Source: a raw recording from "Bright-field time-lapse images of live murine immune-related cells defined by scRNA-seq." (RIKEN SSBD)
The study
The depositors filmed single live mouse cells in bright field, then isolated each with an automated cell picker and assigned its type by single-cell RNA sequencing. One set covers three cell lines (T cell, leukemia, hematopoietic progenitor); the other covers primary blood CD4+ T, CD8+ T and B cells.

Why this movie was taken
It is one of many recordings in a collection linking the bright-field appearance of live cells to a sequencing-defined type; it was not chosen for a particular event. This cell was typed as the leukemia line; the three lines were imaged as a mixture (inferred from the file name). No treatment, stimulus or control is recorded; medium, temperature and substrate are unknown. Greyscale transmitted light, 20x objective, one focal plane, no fluorescent marker: brightness is optical contrast and depends on focus. 30 frames, 1 min apart, 0 to 29 min. The field is a 32 x 32 µm crop, apparently re-centred on the cell in each frame, so travel across the dish cannot be read. Frames were enlarged 4x from 100 x 100 px (0.08 µm per pixel as shown) with one fixed contrast; none were dropped or averaged.

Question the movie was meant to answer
What do the outline, size and internal texture of a single live leukemia-line cell look like over about half an hour, and do they change?

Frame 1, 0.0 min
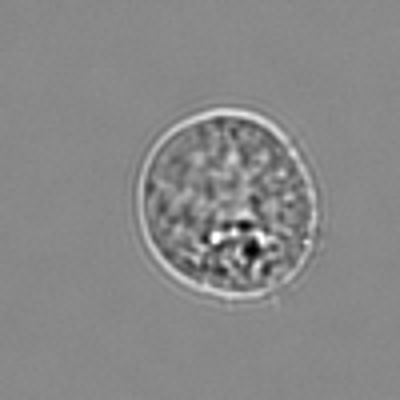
This is a single living mouse leukemia-line cell, a blood-derived cell that probably grows in suspension. In cells of this kind, an actin cortex under the membrane holds the body round, a large nucleus fills much of the volume, and mitochondria, lysosomes and lipid droplets crowd the remaining cytoplasm, often around the centrosome and Golgi. Motors and cytoplasmic agitation keep these organelles moving, while cortical tension and ion and water balance set shape and volume. The recording asks how steady that outline, size and interior remain over half an hour without any recorded stimulus, in a cell whose identity comes from later sequencing.

At the start the cell is nearly round, about 14 by 15 µm, and its continuous, mostly smooth edge suggests an intact membrane under even cortical tension, with no large bleb or leading lamella. Its contents are polarised: strongly refractile granules form an arc and cluster toward one side, while the larger remainder is finely mottled. That larger region probably holds the nucleus, perhaps indented beside the granules, but no nuclear envelope can be traced. The granules could be lipid droplets, lysosomes or vacuoles; without a label, contrast that also depends on focus cannot separate them. One frame shows neither movement nor cell-cycle stage.

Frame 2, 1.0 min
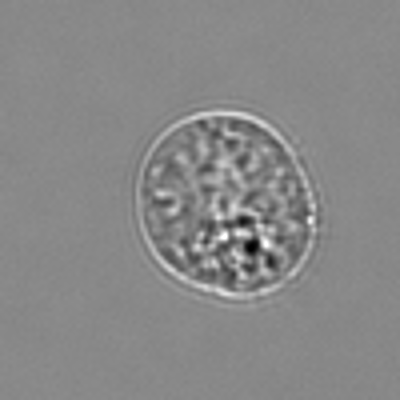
The cell has probably turned slightly as a whole, by about 6-7° within the focal plane, while keeping its form. The outline, the granule cluster and the finely mottled region all shift through similar angles in the same sense, and a small bright bead on the margin of one flank moves the same way, though further. Much of the new-looking mottling is therefore the same texture carried round, not organelles that each travelled.

Some rearrangement remains. The bright arc bordering the granule cluster has broken into separate spots, and a small curved structure now shows near the margin. The largest dark body, about 1 µm across, moves least, at the heart of the cluster. That leftover change fits small organelles jostled by motor-driven and thermal agitation around bulkier or better-anchored material, probably gathered near the centrosome; a slight tilt or focus shift could also contribute.

The cell's size is essentially unchanged, giving no sign of swelling or shrinkage. Its outline is a little less even: the margin beside the granule cluster has a shallow indentation, with a gentle bulge next to it. A small local difference in cortical tension could produce this, but one minute cannot show whether it will last.

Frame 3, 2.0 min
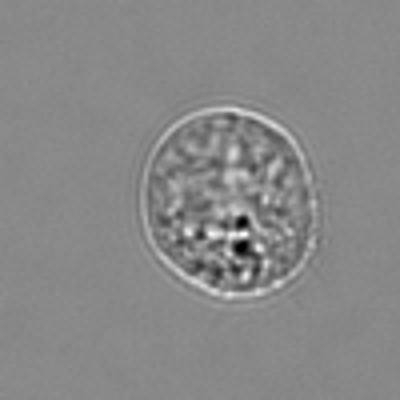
The cell has probably turned back as a unit, by about 13° within the focal plane, opposite to the smaller turn before it. The outline, the mottled region and the granule cluster shift through similar angles. The large dark body swings about 1 µm, while a second one, nearer the cell centre and now rounder and darker, moves less than half as far, as it should if both ride on a turning cell. Their spacing stays near 2 µm, so the pair has turned with the cell and not relative to its outline; no organelle transport or special meshwork is needed.

Bright spots between and beside the dark bodies now form a row, possibly small refractile organelles, though refocusing could contribute to the stronger contrast. The curved structure near the margin is no longer recognisable, so it was either mobile or only briefly in focus.

The notch beside the cluster has relaxed into a gently flattened stretch of edge, which favours a passing fluctuation in cortical tension over the start of a bleb or furrow. Cell size is essentially unchanged, giving no sign of net water gain or loss.

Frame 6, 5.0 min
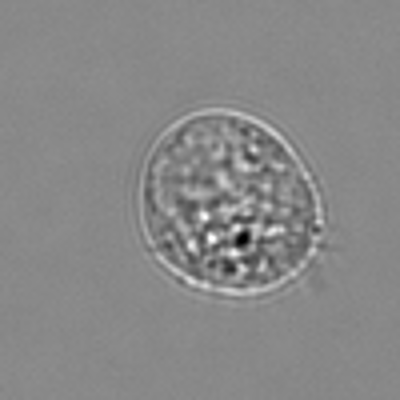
The cell turns again, first a few degrees onward and then back by roughly 9° in each of the next two minutes. Its oval outline turns with its contents: the long and short diameters hold near 15.2 and 13.6 µm, so most of the apparent broadening on one flank is the oval swinging round, not growth or swelling.

A dark spot on the margin, clear at 4 min, moves in the same sense by about 1.2 µm by 5 min and ends at a blunt corner. This could be a local membrane fold or small protrusion, but diffraction at a refractile edge could look similar. Thin streaks up to about 3 µm long extend outside the granule-rich pole at 3 min and lie beside the spot at 4 and 5 min, perhaps filopodia-like projections or retraction fibres. The flattened stretch beside the granules dips inward at 4 min and rounds out by 5 min, so the cortex fluctuates there without committing to a furrow.

The granule cluster stays at its pole. The large dark body blurs and stretches at 4 min, then looks compact again, which fits tumbling or a focus shift better than fusion. Its partner spreads into a dark band and is no longer a distinct body at 5 min, and the bright row has separated into scattered spots.

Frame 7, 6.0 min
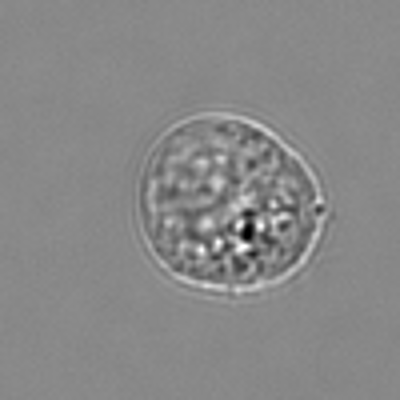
The whole cell has turned further within the focal plane, by about 13-15° and in the same sense as over the two minutes before, carrying its contents with it. The outline, the large dark body, bright granules and the dark spot at the corner all shift through similar angles. Granules moved independently by motors would scatter instead, so much of this minute's displacement is probably not transport. No active force is required: by the Stokes-Einstein relation for rotation (PMC6544661), heat alone would turn a free sphere of this size by roughly 15° in a minute in water-like medium. Fluid movement or cortical changes could add to it.

The corner spot travels about 1.6 µm with the cell, favouring a real surface fold or small protrusion over diffraction at the edge. The corner is now more pointed and the margin on one side has flattened, even dipping slightly, so cortical tension is probably uneven there. Overall size is unchanged.

Some rearrangement remains: the dark body is more elongated, and the band beside it has shortened into a compact spot, through either local movement or a tilt in focus.

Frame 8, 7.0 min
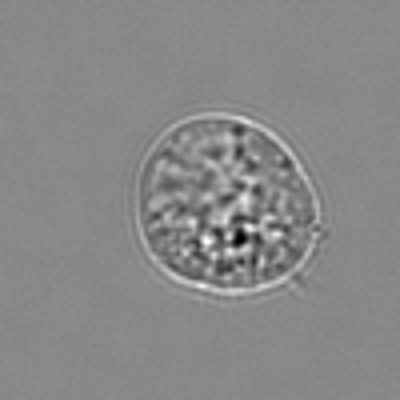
The cell has now turned back, by about 10-13° within the focal plane, reversing much of the previous minute's turn. The outline, the large dark body, the bright granules and the corner spot all return through similar angles, so this movement again needs no organelle transport. A reversal like this is more like the aimless rocking expected of a loosely held cell, from thermal agitation or shifting fluid drag, than a steady drive in one direction.

The corner spot travels about 1.4 µm with the cell but fades, and the corner becomes blunter as the dip in the neighbouring flank smooths out. The cortex is probably evening out its tension around a fold or small protrusion, though the fading could simply mean it is leaving focus. Faint streaks again appear outside the nearby stretch of margin; they could be thin surface projections or diffraction.

The pale arc near the far margin is lost. Much of the mottling has moved with the turn, and the remaining change favours some tilt or refocusing alongside local stirring. Overall size remains steady.

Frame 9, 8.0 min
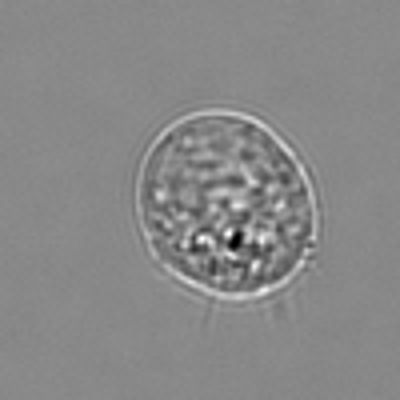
The cell turns on in this returning sense, by about 7° in its interior and 12° at its outline. Because the cell is oval, this swings its long axis nearer to the granule-rich pole and makes it look longer there; its long and short diameters change by only about 0.2 µm. Little true lengthening is needed, and swelling is not indicated. Two flanks have straightened, one beside the granules and one opposite, so cortical tension is probably uneven.

Several thin streaks about 2 µm long radiate from the granule-rich margin, more widely spread than the earlier groups. Their number and recurrence strengthen the case for filopodia-like projections or retraction fibres over simple diffraction, though their contrast is too weak to settle it. In Jurkat leukemia cells, filopodia also arise mainly from a region rich in CD63, a late-endosome and lysosome protein (PMC6706139). If these are fibres touching the substrate, they could be limiting how freely the cell turns.

The corner fold travels about 1.4 µm with the turn and now appears as two or more small dark spots, so it did not simply leave focus. The large dark body swings in the same sense by about 10° and is clearly elongated. The dark cap is lost and a bright granule becomes curved, through local rearrangement or a tilt.

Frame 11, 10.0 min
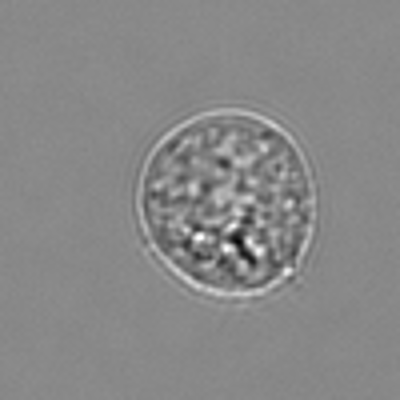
The cell rests and then turns again in the returning sense. Between 8 and 9 min it turns only about 2°. In the next minute the outline, the mottled region and the outer cytoplasm turn by about 11-16°, and the main dark body, now a band, shifts less, by about 8°. The corner fold goes further, sliding about 2.7 µm or 21° along the margin, and becomes a bright bead beside a notch. Whole-cell turning therefore carries most of the movement, with some cortical flow or tilt probably adding the rest.

The radiating streaks fade by 9 min and are largely gone at 10 min, through retraction, detachment or loss of focus. The straightened flank opposite rounds out, so tension there is probably evening out; size holds steady.

Inside, the large dark body is compact at 9 min, beside a brief bright streak, but by 10 min appears as a bent, branching dark band about 2.5 µm long, flanked by bright granules. Granules crowding around it could outline such a band, as could several bodies lining up; fusion cannot be inferred.

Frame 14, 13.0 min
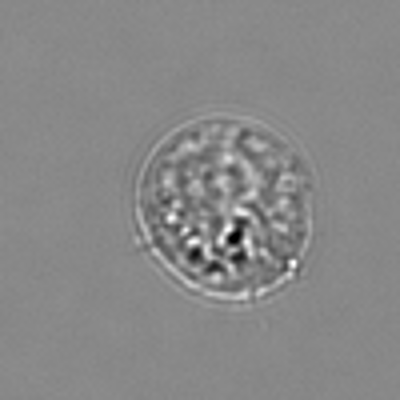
The cell almost stops turning in the focal plane, while its margins show that it probably tilts or shifts through focus. The bead at the corner fades to a faint spot at 11 min and is lost by 12 min, then a bright bead with a dark companion returns at 13 min within about 1 µm of its old position. A persistent fold moving in and out of focus fits this, as does one that flattened and re-formed. At 13 min two further small breaks interrupt the granule-side margin, one with a faint streak outside, possibly thin projections. The far margin dims at the same time, so focus or tilt could have revealed them all together. Cell size holds.

The bent dark band persists through 12 min, then resolves into a compact body about 1 µm across with another beside it, favouring several bodies lined up over a fused one. Two smaller dark bodies, traceable nearby since 11 min, now look larger and darker, through focus or clustering. The mottling coarsens across the larger region, but no nuclear boundary becomes clear.

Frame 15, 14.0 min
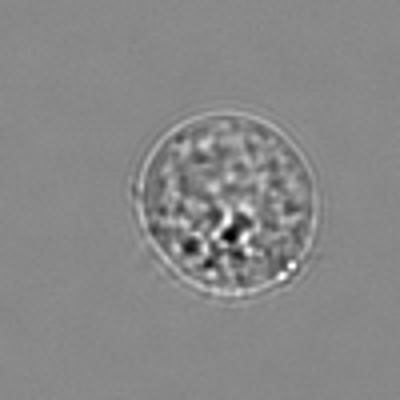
The cell has rounded up slightly, and its edge is now even almost all the way around, so cortical tension is probably more uniform. It looks up to 0.5 µm wider while its length barely changes, but one margin was faint a minute earlier, so part of that may be refocusing; swelling is not indicated. Both breaks in the granule-side margin are gone as the dim far margin sharpens, strengthening the view that focus or tilt contributed to them. A tiny dark spot on another flank could be a short projection.

The corner feature persists as two bright beads about 1 µm apart. The first has moved only slightly, and the second was already faintly present beside it. Two edges of a fold, paired short projections or attached particles would fit.

The four dark bodies keep their arrangement and shift together by about 5-8° in one sense, in step with the surrounding cytoplasm. The cell has therefore probably turned a little, and the bodies remain separate but confined to one pole without needing transport. Two of them look smaller or fainter, weakening the suggestion of clustering.

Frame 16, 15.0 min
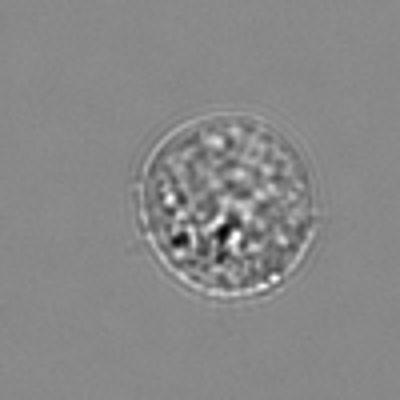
The whole cell has probably turned again within the focal plane, by about 13-15°, in the same sense as the small turn a minute ago. The pair of bright surface beads travels about 2 µm along the margin while keeping its spacing near 1.1 µm, and the mottled region and the two main dark bodies in the granule cluster swing through similar angles. Surface and interior move together, so a loosely held cell turning under thermal agitation, fluid drag or uneven cortical forces explains this better than organelle transport or cortical flow alone. The shared movement also suggests that the beads are attached to the cell.

Some change remains beyond turning. The central dark body stretches, the smaller bodies shift or fade, and a bright granule appears near one flank, through local stirring or refocusing. That flank now carries a shallow bulge with small breaks at its ends, and another break with a faint streak lies opposite, perhaps from locally uneven cortical tension. Part of the far margin dims, so tilt may contribute. Cell size holds.

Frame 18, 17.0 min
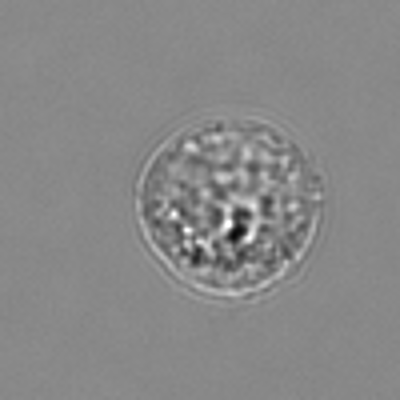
The whole cell has probably turned back in the focal plane. It moves little or slightly backward by 16 min, then swings about 12-18° by 17 min, opposite to the turn at 15 min. The central dark body, its neighbours and the outline share this sense, and the corner fold travels about 1.6 µm along the margin, or 12°, with them. The reversal argues against one steady drive: a loosely held cell is rocking, through thermal agitation, changing fluid drag or uneven cortical forces. The smaller surface angle of the fold leaves room for some cortical slip or tilt.

The fold dwindles from two beads to one, then to a weak break, so it is flattening or leaving focus. The margins away from the granule pole are faint at 17 min, which favours tilt or a focus shift. A small bead with dark spots now projects at the next flank, about where this turn would carry the faint streak seen there at 15 min; a short attached projection fits, though none showed at 16 min.

The shallow bulge on the opposite flank has smoothed out, suggesting cortical tension evened again. A second dark body now lies beside the central one, ringed by bright granules, through clustering or refocusing. Cell size holds.

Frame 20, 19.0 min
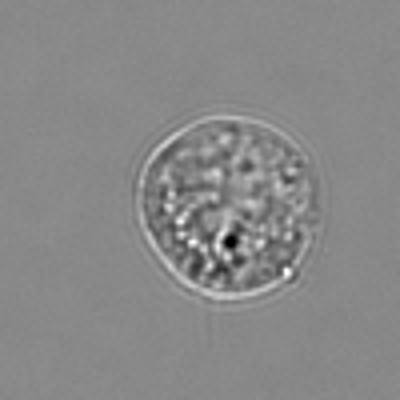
The cell has largely stopped turning, moving only a few degrees in two minutes: the corner fold stays within about 0.8 µm of its place at 17 min. Its weak break becomes a bright bead at 18 min and a stronger one at a blunt corner at 19 min. The fold was therefore probably leaving focus rather than flattening away, although it could have re-formed. The flanks beside it and on the opposite side look straighter, probably through uneven cortical tension. One flank stays faint throughout, a sign that the cell is tilted or partly out of focus; its size shows no clear change.

The central dark body moves about 0.7 µm toward the granule-side margin, mostly after 18 min, and becomes compact and round. With the fold nearly still, local transport or cytoplasmic stirring now explains this better than whole-cell turning, though tilt remains possible. Its companion is lost by 18 min, weakening the case for clustering, while bright granules form a clearer arc along one flank.

The small projection on the other flank is no longer distinct. A margin spot appears only at 18 min, and faint streaks extend outside the granule-rich pole at 19 min, possibly thin fibres or diffraction.

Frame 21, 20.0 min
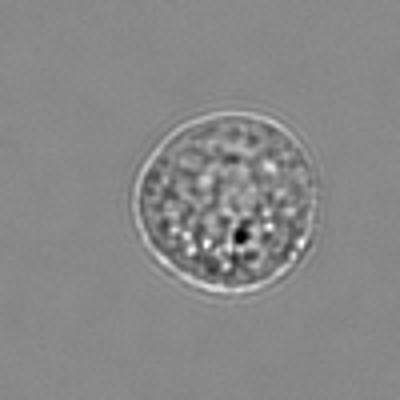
The cell has probably turned again as a unit, by about 18-20°, ending the pause seen from 17 to 19 min. The sense is that of the turn at 17 min and opposite to that at 15 min. The outline, the mottled region, the central dark body and several bright granules all share it, the central body moving roughly 1 µm while keeping its distance from the cell centre. That pattern fits whole-cell rotation, from thermal agitation, fluid drag or uneven cortical forces, better than organelle transport.

The surface fold moves the same way and again appears as two bright beads about 1.2 µm apart, close to their spacing at 14-15 min. Its persistence supports one attached structure changing orientation or focus. The brighter bead lies about where the turn would carry the single bead seen before, some 2.5 µm along the margin, but the other could instead be its successor.

The blunt corner and neighbouring breaks have smoothed, and the cell is rounder. It looks wider, chiefly because a faint flank has sharpened, with little change in length, so swelling is not indicated. The faint streaks at the granule-rich pole are gone, and some of the change in mottling suggests tilt or refocusing too.

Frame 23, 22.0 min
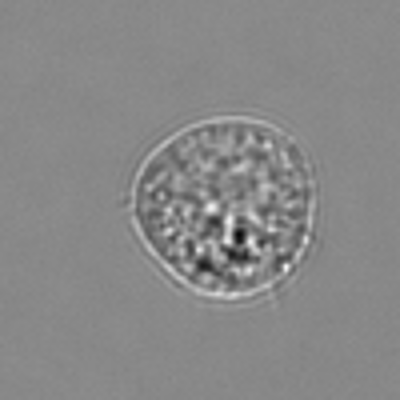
The cell has paused its turning while its surface becomes uneven again. The central dark body stays within about 0.4 µm of its place, and a darker neighbour toward the granule-side margin drifts only about 0.5 µm, so whole-cell rotation contributes little. The surface beads almost vanish at 21 min, when thin streaks extend outside that margin and the far margin dims, so part of their loss is probably tilt or focus. At 22 min two beads are back, but about 2.7 µm apart instead of 1.2 µm. This weakens the earlier reading of one fold with fixed spacing: cortical flow may have separated them, new folds may have formed, or different beads of a row may have come into focus.

The opposite flank breaks at 21 min, then forms a blunt corner with faint streaks outside at 22 min, while neighbouring edges straighten. Locally uneven cortical tension or short projections fit; size holds.

Inside, a bright rod about 2 µm long persists beside the dark body from 21 min, perhaps an elongated organelle or aligned granules. The dark bodies below it merge visually into a band, through crowding or focus; fusion cannot be inferred.

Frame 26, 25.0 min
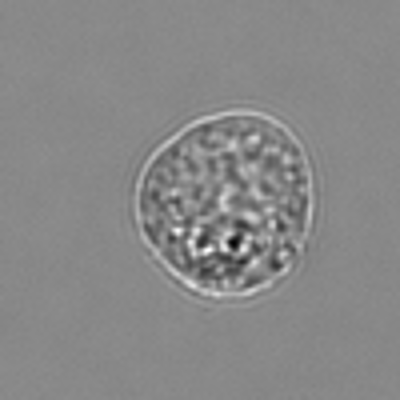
The cell becomes slightly longer toward its poles as its surface tension stays uneven. One flank of the larger mottled region flattens from 23 min and dips slightly by 25 min. The cell gains about 0.4 µm in length and loses about 0.3 µm in width, so redistribution under uneven cortical tension fits better than swelling.

The central dark body creeps about 0.6 µm toward the granule-side margin, mostly after 23 min and with little turning. Local transport or stirring fits, though tilt is possible. The bright rod splits into spots at 23 min, then a crescent and finally a ring of spots surround the body, favouring aligned granules over one elongated organelle. A second dark body, similarly ringed, appears nearby at 25 min, by movement or refocusing.

The surface beads lie only about 1.6 µm apart at 23 min, fade, and leave a broken margin by 25 min, so their wide spacing was not lasting separation. The opposite corner's streak disappears and returns before it is lost again, which fits a projection passing through focus. The far margin dims and sharpens meanwhile, supporting some tilt or focus change.

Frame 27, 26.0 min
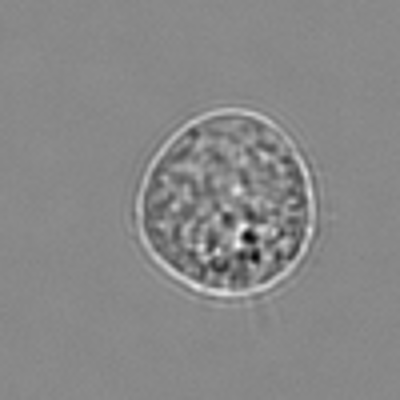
The cell has probably turned again as a unit, by about 11-16°, in the same sense as at 17 and 20 min, ending a spell of little turning since 20 min. The central dark body swings about 1.3 µm, roughly 20°, around the cell centre at almost constant distance. A smaller dark body nearer the granule-side margin probably follows in the same sense by about 14°. A loosely held cell rocking under thermal agitation, fluid drag or uneven cortical forces fits better than organelle transport; the unequal angles leave room for local stirring.

The cortex has evened out: the dip in the far flank and the broken margin beside the granules both smooth away, while size holds. A weak bright spot now sits on the margin about where this turn would carry the fold, so the fold may persist. Faint streaks outside the granule-rich pole could be thin fibres or diffraction.

The second dark body loses its bright ring and becomes faint, while the central body keeps only a partial crescent. Granules have dispersed or, with mottling changing widely, tilted out of focus.

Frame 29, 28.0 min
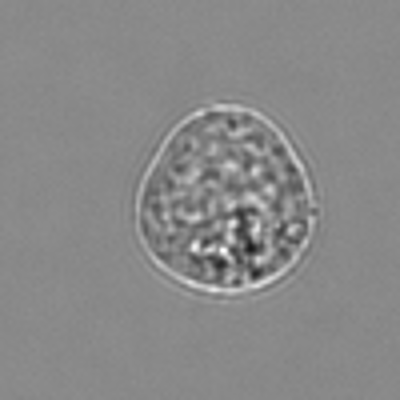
The cell turns a further 7-8° in the same sense by 27 min, then nearly stops, and becomes pear-shaped, tapering at the larger mottled end while its granule-rich pole rounds out. One flank dips inward at 27 min; by 28 min the dip has eased, leaving both flanks nearly straight. With overall length and width little changed, uneven cortical tension explains this better than volume change.

The central dark body holds its place until 27 min, so the outline and outer cytoplasm turn a little past it. By 28 min its likely successor, about 1 µm closer to the granule-side margin, forms the end of a dark band about 3 µm long between bright granules. A similar band at 10 min later resolved into separate bodies, so alignment or crowding is more likely than fusion. A ringed body about 2 µm across near one flank stays within roughly 0.5 µm between 27 and 28 min, in keeping with the cell being nearly still. It could be a vacuole, a droplet or granules around a refractile core.

A dark notch interrupts the margin near it at 28 min, possibly the fold returning or a new projection. The streaks outside the pole are gone.

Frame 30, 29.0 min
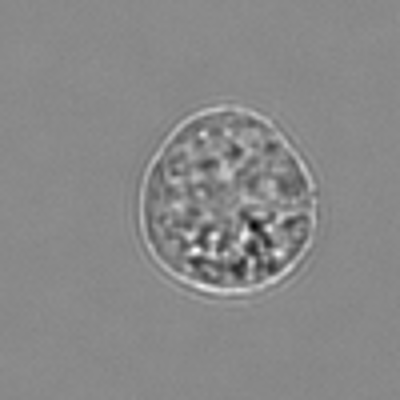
The contents of the cell have probably turned again, by about 10-15° in the focal plane, in the same sense as at 26 and 27 min and after a nearly still minute. The dark band in the granule cluster swings to a more oblique angle while staying about 3 µm long; two smaller dark bodies, several bright granules and the margin notch move by similar angles in the same sense. The notch travels about 1.6 µm with them, so a fold or projection attached to the cell fits well. The outline as a whole does not show the same turn, because its shape relaxes at the same time. Thermal agitation, fluid drag or uneven cortical forces explain the shared movement better than organelle transport.

The ringed body is not clearly carried along: only a duller disc under a dark arc lies near its old place, so it may have been a chance ring of granules rather than one vacuole or droplet. Much of the mottling also changes, through stirring or some tilt.

One flank has rounded, easing the pear shape, while the other stays straight. At about 14 by 15 µm the cell ends near its starting size, with its granule-rich pole kept and its cortex fluctuating without large blebs or a furrow.

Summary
Leukemia-line cells probably live in suspension, where an actin cortex under the membrane resists internal pressure and keeps the cell round, while motors and agitation stir the organelles. This cell stayed about 14-15 µm across for 29 min, with refractile granules kept at one pole and a finely mottled larger region, probably including the nucleus. Its main movement was rocking as a whole. Outline, mottling and granules usually turned together, by about 9° in a typical minute and up to 20°, and the sense reversed repeatedly: roughly 20° one way by 6 min, some 60° back by 15 min, and some 60° the first way again by 29 min, leaving a net turn of only about 20-25°. The central dark body largely kept its place relative to the turning cell, so most of its travel was not transport. The outline also fluctuated: a pointed corner at 6 min, a rounder form at 14 min, a corner on the opposite flank at 22 min, and a pear shape at 28 min that partly relaxed by 29 min. Uneven cortical tension probably explains these. Surface beads, notches and thin streaks came and went.

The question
The movie answers partly. Outline: a nearly round oval, continuous and changing within minutes, without large blebs or a furrow (0, 6, 14, 22 and 29 min); part of its apparent change in width and length is the oval turning. Size: essentially steady, with the outlined area between about 158 and 164 µm², so no net swelling or shrinkage is evident; one focal plane cannot measure volume. Texture: the coarse polarity persists throughout. Fine texture is partly carried along with each turn and partly replaced from minute to minute; organelle movement, tilt and focus cannot be separated in that second part. Margins away from the granule pole go faint at 13, 15, 17-19, 21 and 23-24 min, which suggests tilt or focus change then. Organelle identity and cell-cycle stage cannot be read. One cell shows nothing specific to leukemia: another cell typed as the same line in this collection put out large bulges within the half hour.

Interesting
First, the granule-rich pole persisted and turned with the cell. Granules could be confined around the centrosome and Golgi, which are often closely associated in interphase (PMC8834581), or simply excluded by the nucleus. Persistence is well supported, the cause is a guess. Label DNA, centrosome, lysosomes and lipid droplets, then depolymerise microtubules with nocodazole.

Second, the surface may carry a recurring fold or projection: a dark spot at 4-9 min, beads at 10, 13-16 and 18-20 min, widely spaced beads at 22 min and a notch at 28-29 min. Its bearing mostly follows the turning cell, which supports something attached, but I am unsure it is one structure. Streaks come mostly from the granule-side margin; in Jurkat cells, filopodia arise mainly from a CD63-rich region (PMC6706139). Membrane and F-actin labels with rapid focal stacks would separate folds, filopodia and attached particles.

Third, the rocking may be mostly thermal. The Stokes-Einstein relation for rotation (PMC6544661) predicts about 13-17° in a typical minute for a free sphere of this size in water-like medium, more than the 9° seen, so no active force is needed; contact with the dish or thin fibres could slow it. Confidence in the rocking is high for most minutes, and in its cause low to moderate. Track DNA and surface beads in three dimensions at intervals of seconds, in still medium, in thickened medium, and with myosin inhibition; neighbours turning together would point to flow.

